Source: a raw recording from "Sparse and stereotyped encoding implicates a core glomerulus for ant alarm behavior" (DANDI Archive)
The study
The authors image odour-evoked calcium signals in the antennal lobe, the brain's first smell centre, of living clonal raider ants (Ooceraea biroi), using alarm pheromones, general odorants and a paraffin oil control, to ask how alarm pheromones are represented across glomeruli and how alike this is between individuals.

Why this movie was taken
It is one of many unilateral alarm pheromone recordings across ants, odours and concentrations, not chosen for what it shows. A worker 92-99 days into adulthood (ObirOrco-QF2, 15xQUAS-GCaMP6s, ie1-DsRed) received 48% 6-methyl-5-hepten-2-one from 2.3 to 7.3 s (the raw file says triggered at 3 s). GCaMP6s in olfactory sensory neuron axons brightens as calcium rises. Two-photon, right lobe; up is lateral, right anterior, though the picture may be rotated or mirrored. 40 volumes, 0.83 per second, 0-47.18 s; 0.385 µm pixels. Left: fluorescence, maximum projection of 8 of 33 planes (35-140 µm deep, 15 µm apart), dim planes brightened. Right: largest dF/F among those planes against the first two volumes, black 0% or less to white +182%; falls are hidden. Sideways shifts were cancelled, but residual movement, depth drift and bleaching can remain, giving speckle or bright edges. Depth is lost in projection; no glomeruli are labelled.

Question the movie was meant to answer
Does fluorescence in the antennal lobe change around this odour, and if so where, when and for how long?

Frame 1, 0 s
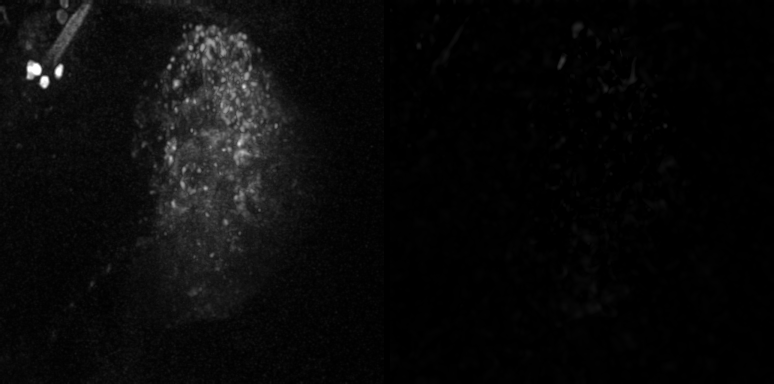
The antennal lobe is at rest, before the odour arrives. Olfactory sensory neurons in the antenna detect odorants with receptors that pair with the co-receptor Orco, and their axons end in glomeruli, where they contact projection neurons and local interneurons. In insects generally, axons from neurons sharing a receptor converge on the same glomerulus, so an odour becomes a spatial pattern of active glomeruli; clonal raider ants have around 500. Here GCaMP6s sits in the sensory axons, so the signal reports calcium entering the lobe's input terminals as spikes arrive, not the output of the lobe.

The experiment asks which terminals answer 6-methyl-5-hepten-2-one, an alarm pheromone, and for how long. At this high concentration, receptors with weaker affinity may also be recruited.

Resting fluorescence already outlines the lobe as an elongated field of puncta and patchy neuropil, probably axon bundles and terminals with basal GCaMP6s. This brightness reflects expression and axon density as well as resting calcium. The very bright round bodies and the fibre-like strand outside the lobe are of uncertain identity. The dF/F map is nearly empty, as expected because this volume helps define the baseline; its faint flecks are most simply noise or slight movement, so no response can be claimed.

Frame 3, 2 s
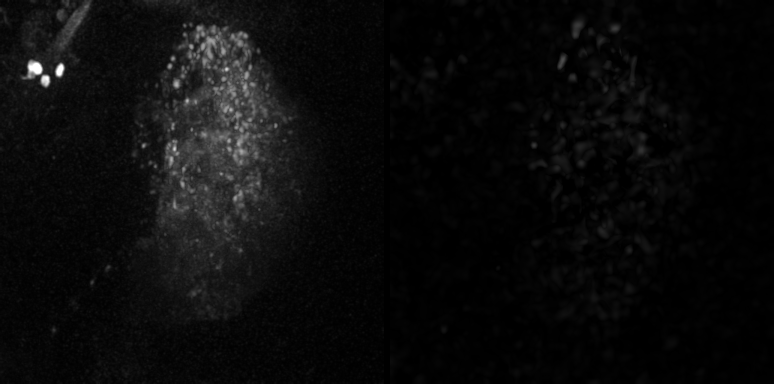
The lobe has not yet shown a convincing odour response. This volume falls about when the odour is switched on, and vapour must still reach the antenna, bind receptors and trigger spikes before calcium rises in the axon terminals. GCaMP6s then adds its own delay.

The dF/F map now carries faint, scattered flecks through much of the lobe, but no glomerulus-sized patch stands out. A weak, broad onset of calcium entry is possible. The simpler reading is a slight shift in depth: the strand outside the lobe dims, some puncta change in brightness, and flecks also appear near that strand, beyond the lobe. This is also the first volume not used for the baseline, so more apparent change is expected even from a resting lobe.

A true response should grow over the next volumes and stay in the same terminals.

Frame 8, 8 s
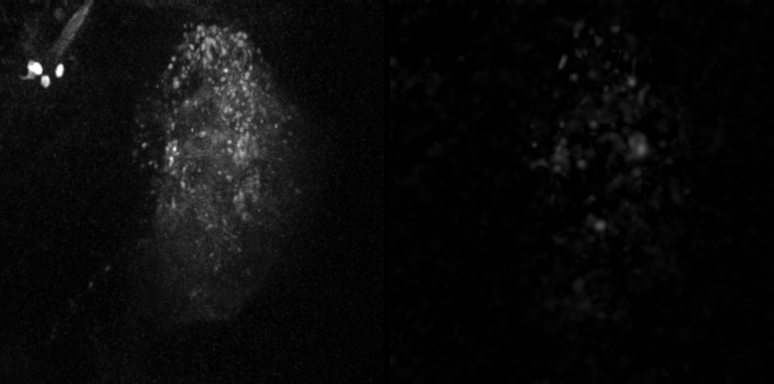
Calcium now appears to be rising in a few restricted groups of sensory axon terminals, the first plausible odour response. The clearest is a rounded patch in the middle of the lobe, on the side away from the external strand. Through 7 s it is no brighter than the flicker of 2-4 s; at 8 s it stands out, and its own fluorescence rises for the first time. A second group, in the more medial half, emerges at 7 s and strengthens. A small spot nearer the lateral end also becomes clearer over the last few volumes. The compact shapes of the first two fit input to single glomeruli better than the earlier flicker does, while most of the lobe stays near baseline.

The onset comes about 6 s after the recorded switch, just after the odour ends at 7.3 s. Such a lag need not be abnormal: the same laboratory reports a 3 s valve delay with this olfactometer and typically detects no response in the first five volumes (PMC11265976). Gradual receptor recruitment and GCaMP6s integration could add to it. Depth drift remains possible, because flecks at the lateral end have persisted since 2 s and so probably are not odour-evoked. Whether these patches peak and decay will help separate response from drift.

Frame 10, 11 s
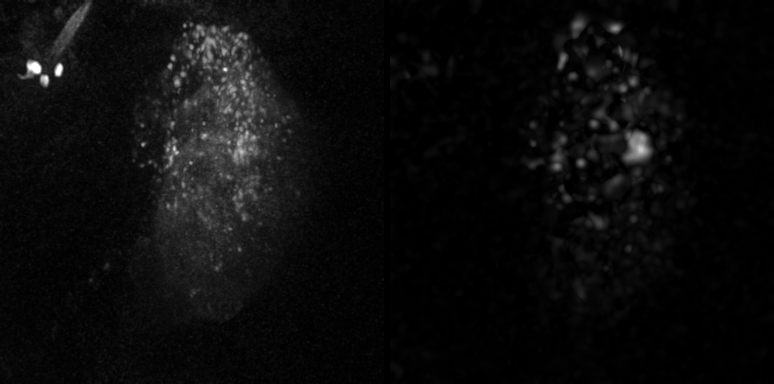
The middle patch of sensory terminals now dominates the lobe, and its calcium signal is still climbing about 4 s after the odour ended. It brightens modestly by 10 s, then steeply by 11 s, filling out into a broad, rounded, lobed area. That growth in place fits input to one glomerulus, or two touching ones, probably sustained by lingering vapour or prolonged receptor neuron firing; GCaMP6s decay alone could slow a fall but not drive this rise.

The more medial patch does not follow: it becomes dimmer and more diffuse by 11 s, so its link to the odour is weaker than I suggested at 8 s. A faint, broader patch between the two is slowly emerging.

Depth drift is also growing. Small flecks strengthen across the lateral half and appear around the bright bodies outside the lobe, while some resting puncta change. The lateral spots are therefore poor evidence of a response, and drift may inflate the main patch too.

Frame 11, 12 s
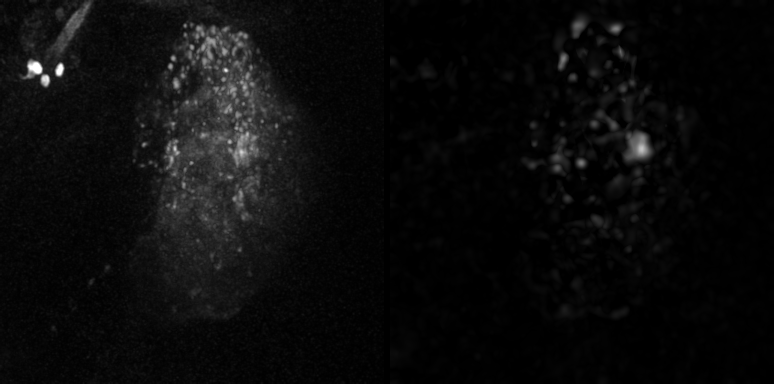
The sensory terminals in the middle patch are probably still gaining calcium almost 5 s after the odour ended, although the dF/F map suggests a pause. In the fluorescence view the patch edges up, from about 23% above rest at 11 s to about 27% now, while its dF/F falls by roughly a sixth. The two can disagree because the map takes the largest relative change at any depth, so a dim plane at the edge of the glomerulus can set its value when the tissue moves. Receptor neurons are therefore probably still firing, driven by remaining vapour or slow receptor shut-off.

The fall in the map is shared by its surroundings. The faint broader patch weakens, many small flecks in the lateral half fade, and soft shapes appear beside the strand outside the lobe, pointing to another depth shift. The drift I called growing at 11 s is therefore better read as fluctuating movement, which may have exaggerated that steep dF/F rise and now hides a smaller real one. The faint broader patch is at best a brief, weak input.

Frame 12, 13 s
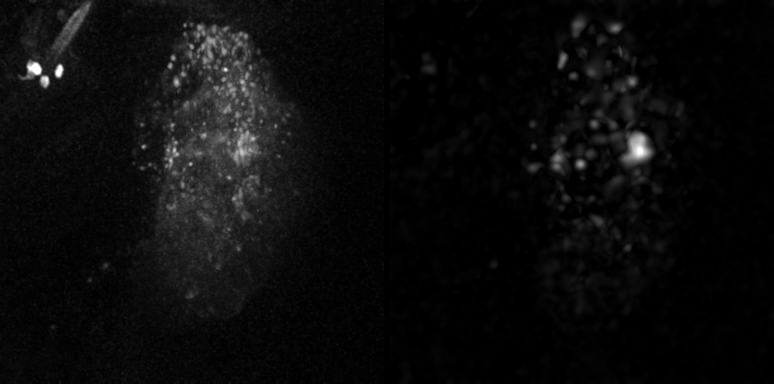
The sensory terminals in the middle patch hold still more calcium, about 6 s after the odour ended. The fluorescence view and the dF/F map now agree: the patch is about 36% above rest in the first, and brightens again in the same place in the second, with a few pixels of its core reaching the display ceiling. The dimmer part on its lateral side and the extension toward the strand side rise with the core. This common rise fits one glomerulus, or neighbours driven together, with receptor neurons probably still firing to lingering vapour or through slow receptor shut-off.

The dip and rebound of the map within two volumes are more likely movement in depth than a pause and restart of firing. Small spots across the lobe and a fleck near the external bright bodies also strengthen, while the medial half gains only faint, diffuse change. The faint broader patch barely recovers. Sustained input to the middle patch therefore remains the best-supported response, and its peak has probably not yet come.

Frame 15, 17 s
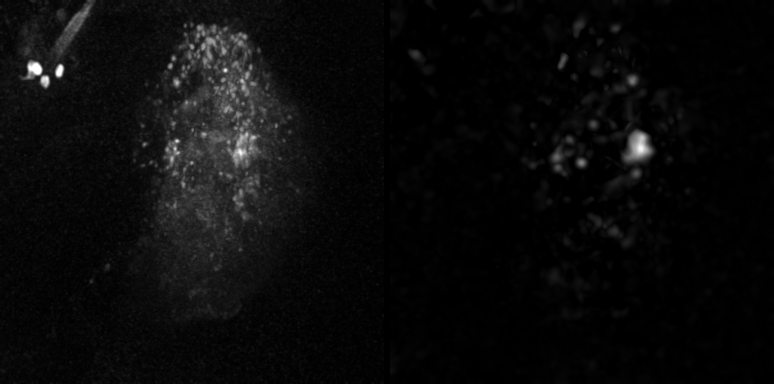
The sensory terminals in the middle patch keep slowly loading calcium, about 10 s after the odour ended. In the fluorescence view the patch climbs unevenly from about 36% above rest at 13 s to about 43% at 16-17 s, while the rest of the lobe dims slightly. Its dF/F instead eases by about a tenth after 15 s, so the map alone would suggest a plateau. GCaMP6s decay alone should have produced a clear fall by now, so calcium is probably still entering these axons, through lingering vapour or slow receptor shut-off.

The surroundings behave differently. Flecks across the lateral half and strand side are strongest at 15 s, thin at 16 s and have mostly faded by 17 s, while the lobe's medial edge comes and goes, as expected if the tissue moves in depth. The patch survives this and gains fluorescence, which makes movement a poor explanation for it and strengthens the case for sustained glomerular input. The faint broader patch lasts to 16 s but weakens with the flecks, so it remains doubtful. A small spot just medial to the main patch becomes clearer, but is too small to call a response.

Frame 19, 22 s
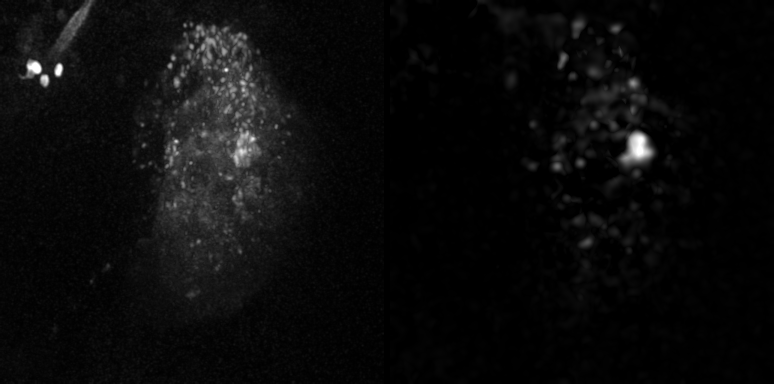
The sensory terminals in the middle patch have reached a calcium plateau, about 11-15 s after the odour ended. In the fluorescence view they rise once more by 18 s, to about 55% above rest, and then hold within a few per cent through 22 s, while the rest of the lobe stays near 5% below its starting level. Calcium entry and removal are then roughly in balance, probably because receptor neurons still fire to lingering vapour or through slow receptor shut-off.

The dF/F map gives a less steady picture: the patch strengthens by 19 s, dips at 21 s and is brightest at 22 s, its core reaching the ceiling and its strand-side extension moving with it. Since the fluorescence does not follow these swings, they more likely reflect depth movement than bursts of firing.

A faint, diffuse band appears just lateral to the patch from 18 s and persists. It could be weak input to neighbouring glomeruli, but similar soft shapes arise outside the lobe, so drift is at least as likely. The small spot just medial to the patch fades slightly in the map, so it gives no sign of a growing response.

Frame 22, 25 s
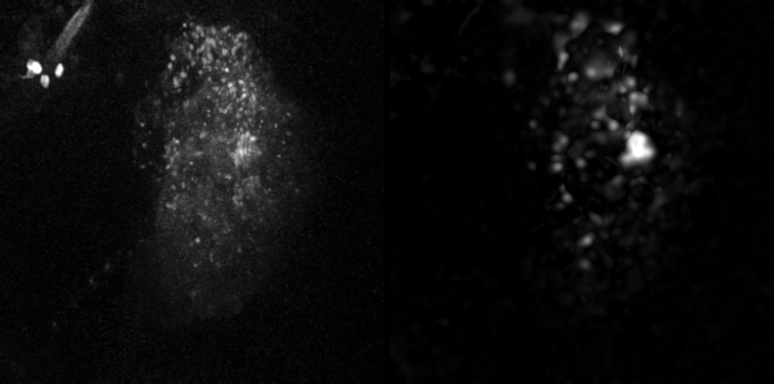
The sensory terminals in the middle patch hold their calcium plateau about 18 s after the odour ended, with no sign of recovery. The saturated core and strand-side extension brighten in the dF/F map, most clearly by 24 s, but the patch's fluorescence stays about 50-55% above rest, as it has since 18 s. The map's gain is therefore weak evidence for more calcium entry, and many small spots across the lateral half strengthen at 24-25 s as the medial edge shifts, so movement in depth is the likelier cause. Lingering vapour or slow receptor shut-off still best explains the duration.

Two other places change in fluorescence as well as in the map. Lateral to the patch, the diffuse band gives way to discrete spots and a small arched area that climbs steadily. In the medial half, a spot only a few micrometres across flares abruptly at 23 s, about doubling in fluorescence, and stays raised. Late input or spontaneous firing in a few axons could do this, but so could a bright punctum moving into a sampled plane.

A soft, rounded area near the lateral end also grows, but its fluorescence does not, so drift is likelier there.

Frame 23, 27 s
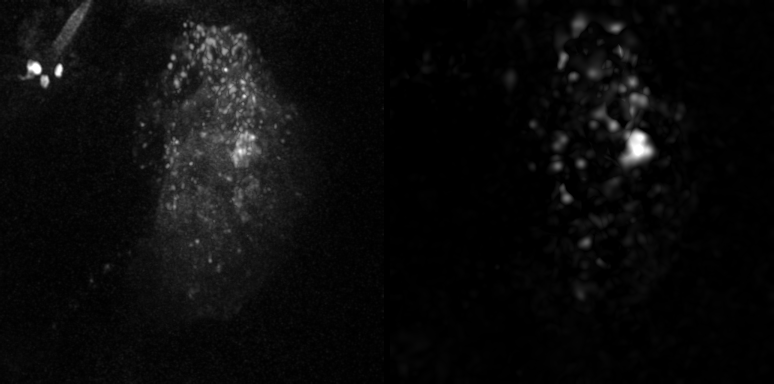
The sensory terminals in the middle patch remain strongly loaded with calcium about 20 s after the odour ended, and they show no clear decay. The patch keeps its outline and saturated core. Its strand-side extension looks slightly dimmer, but by no more than the earlier flicker, so I would not call this the start of recovery. Receptor neurons feeding this glomerulus, or adjoining glomeruli, are probably still firing, through lingering vapour or slow receptor shut-off.

The surroundings again separate from the patch. The soft area near the lateral end, which is likelier drift than late input, dims, as do diffuse shapes on the medial side of the patch. The strand outside the lobe also dims in the fluorescence view, so a small depth shift is the simplest common cause. Many discrete spots in the lateral half stay in place but weaken together, more like displacement easing than graded glomerular input.

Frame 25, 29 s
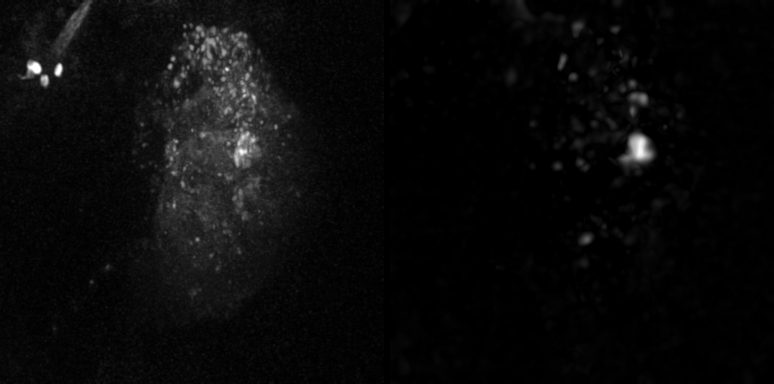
The sensory terminals in the middle patch still hold high calcium about 22 s after the odour ended, although the dF/F map suggests a decline. There the patch loses about a fifth of its signal between 27 and 29 s, the core drops just below the display ceiling, and the strand-side extension dims and narrows. In the fluorescence view the patch does not fall: it reaches about 58% above rest at 29 s, while the rest of the lobe continues to dim.

The receptor neurons are therefore not visibly shutting off. Most flecks across the lateral half and strand side fade abruptly in the same volume and resting puncta change, so the tissue has probably moved back toward its baseline depth, and movement had inflated the patch's brightest dF/F values. The patch's survival in both views while its surroundings empty is strong support for genuine, prolonged glomerular input.

Two small places outlast the emptying. The arched area just lateral to the patch remains bright in fluorescence, and the medial spot that flared at 23 s is still raised. Weak late input is possible at both, but residual displacement could leave the same mark.

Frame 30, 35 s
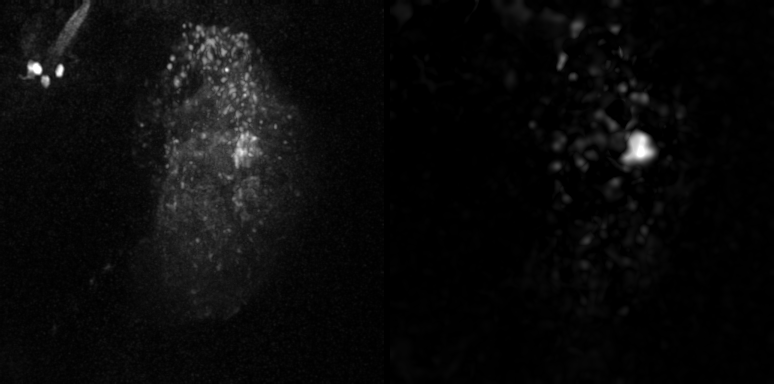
The sensory terminals in the middle patch still hold high calcium about 28 s after the odour ended, with no net recovery. In the dF/F map the patch brightens at 31 s, weakens through 33-34 s as its strand-side extension dims, then regains a saturated core and the extension at 35 s. The fluorescence view does not share the main dip: at 33 s the patch is at its brightest so far, about 65% above rest, before a one-volume drop at 34 s and a return to about 55% at 35 s.

A pause and fresh burst of firing are therefore not needed. Small spots through the lateral half strengthen at 31 s, empty at 33 s and partly return by 35 s, so tissue movement probably drives most of these swings. The axons within the patch stay bright in the same positions throughout, which favours prolonged receptor neuron input over one bright structure shifting into view, although drift still limits how exactly the level can be read.

The arched area just lateral to the patch persists but is dimmer at 35 s, while the patch brightens, so the two do not share all their changes. Its origin remains uncertain.

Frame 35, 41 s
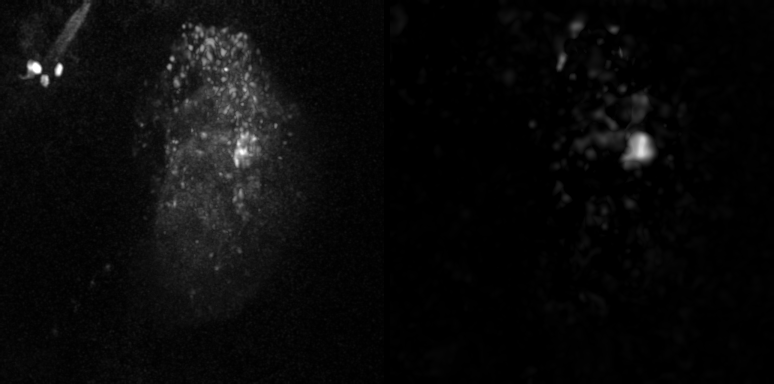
The sensory terminals in the middle patch still hold high calcium about 34 s after the odour ended, with no secure decline. The core stays near the display ceiling to 40 s in the dF/F map, then dims at 41 s without losing its outline. In the fluorescence view the patch remains about 50-60% above rest and is at the top of that range at 41 s. Many small lateral spots fade from the map in the same volume, so tissue movement rather than easing of receptor neuron firing explains the dimming best.

Two weaker areas beside the patch outlast that flicker. A faint band reaching from it toward the strand side persists throughout, clearest at 38-39 s, and could be axons supplying the patch or weak input to neighbouring terminals. Its fluorescence does not rise, so the change is small or confined to a dim plane. Just lateral to the patch, near the earlier arched area, a few spots merge by 38 s into a soft wedge that remains at 41 s. Late glomerular input there is possible, but both areas are dim and arise when slow depth drift should be large, so neither is a secure odour response.

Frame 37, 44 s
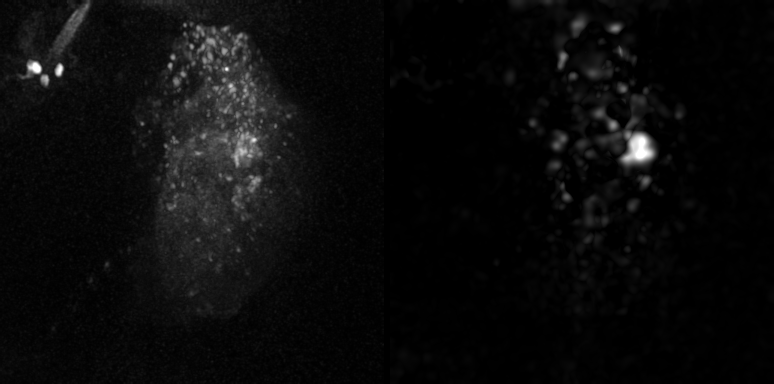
The sensory terminals in the middle patch still hold high calcium about 37 s after the odour ended, but the two views now move in opposite directions. In the dF/F map the core brightens at 42 s and saturates again by 44 s, and the extension toward the strand side strengthens with it. In the fluorescence view the patch dims, from about 60% above rest at 41 s to about 46% at 44 s, while the rest of the lobe hardly changes.

Renewed receptor neuron firing would not produce that combination. Small spots across the lateral half and strand side return over the same two volumes, thin ring-like outlines appear medial to the patch, and neuropil just medial to it changes form, all as expected if the tissue moves in depth again. The dimming could be the first easing of input to the patch, or the glomerulus leaving its brightest plane.

The weaker areas do not explain the patch. The band toward the strand side becomes patchier but is no weaker overall, and the wedge just lateral to the patch persists without growing.

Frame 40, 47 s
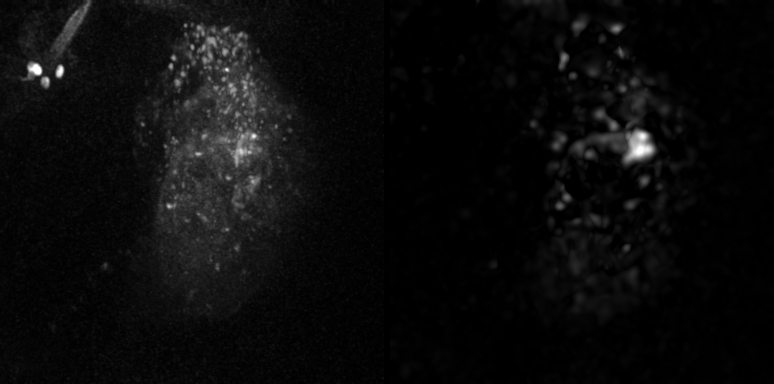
The sensory terminals in the middle patch end the recording still well above baseline, about 40 s after the odour ended. Their signal now eases in both views: dF/F falls steadily from 44 s, leaving two brighter cores, and fluorescence sinks from about 46% to about 35% above rest while the rest of the lobe holds steady. Unlike earlier dips, this one is shared, so the input may at last be weakening. It is not established recovery, because new mottling spreads through the medial half and resting puncta change, pointing to another depth shift.

The band reaching toward the strand side strengthens and becomes a continuous arch by 47 s. It could be axons or neighbouring terminals, but it rises as the patch falls and its fluorescence barely changes, so shared drive is unlikely. The wedge just lateral to the patch becomes more diffuse.

The best-supported odour response is therefore one focal input, to one glomerulus or adjoining ones. It emerged at about 8 s, climbed to a plateau by about 18 s and outlasted the movie. Prolonged firing is the best reading of that plateau, but movement in depth blurs its final level and the start of any decay.

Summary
Olfactory sensory neurons in the antenna detect odorants through receptors paired with Orco, and their axons carry the spikes to glomeruli in the antennal lobe. GCaMP6s in those axons reports calcium entering the lobe's input terminals, not its output. From 0 to 7 s the lobe showed no convincing response. At 8 s, just after 6-methyl-5-hepten-2-one delivery ended, one compact group of terminals in the middle of the lobe began to brighten. Its fluorescence climbed to about 55% above rest by 18 s, held a plateau to about 41 s while the rest of the lobe dimmed by about 13%, and eased to about 35% above rest by 47 s. The dF/F of the patch swung more widely, with a saturated core at 22-25 s and dips at 29, 33 and 41 s that the fluorescence did not share, so those swings were mostly tissue movement. A more medial patch at 7-11 s did not last, a medial spot flared from 23 s, and a small arched area lateral to the patch brightened from about 22 s. Small lateral spots rose and fell with apparent movement.

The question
The movie answers mostly. Fluorescence does change around the odour: one focal area in mid-lobe, on the side away from the external strand and about 10-12 µm across, is at baseline through 7 s, clear at 8-11 s, full by 18 s and still bright at 47 s. Its axon terminals brighten in place and outlast the emptying of surrounding spots, favouring input to one glomerulus or adjoining ones. The same worker's other recording of this odour lights the matching place, from about 10 s and also to the end, whereas its 12% 4-methyl-3-heptanol recording shows no comparable patch there. That repeatability makes drift a poor explanation for the response. Drift still blurs its level and the late easing, full recovery is not captured, no oil control was compared, and the glomerulus cannot be named.

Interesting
1. The terminals kept gaining fluorescence for about 10 s after the odour ended and stayed high for at least 30 s. Lingering vapour or slow receptor shut-off could sustain firing. I am fairly confident in a prolonged response, because two other workers given this odour also kept a raised patch to the end, but not in its cause. In one of them, different terminals brightened within about 5 s, so if that was odour-driven, delivery delay alone does not explain the later onset. Recording antennal neurons with a vapour detector would separate firing from delivery.

2. The patch is lobed and ends with two cores, which could be adjoining glomeruli or compartments of one. Confidence is low, because depth shifts also reshape it. Finely spaced planes with a neuropil label, plus a concentration series, would test this.

3. Even at 48%, only one focal area responded convincingly. That fits published work in this ant, where alarm pheromones activate only a small fraction of some 500 glomeruli (PMC11265976). Confidence is moderate: the eight displayed planes may miss glomeruli, the late arched area and the medial spot may be weak input or movement, and falls are hidden. Analysing all planes with signed dF/F, over repeated odour and oil trials, would show whether other glomeruli respond weakly or are suppressed.

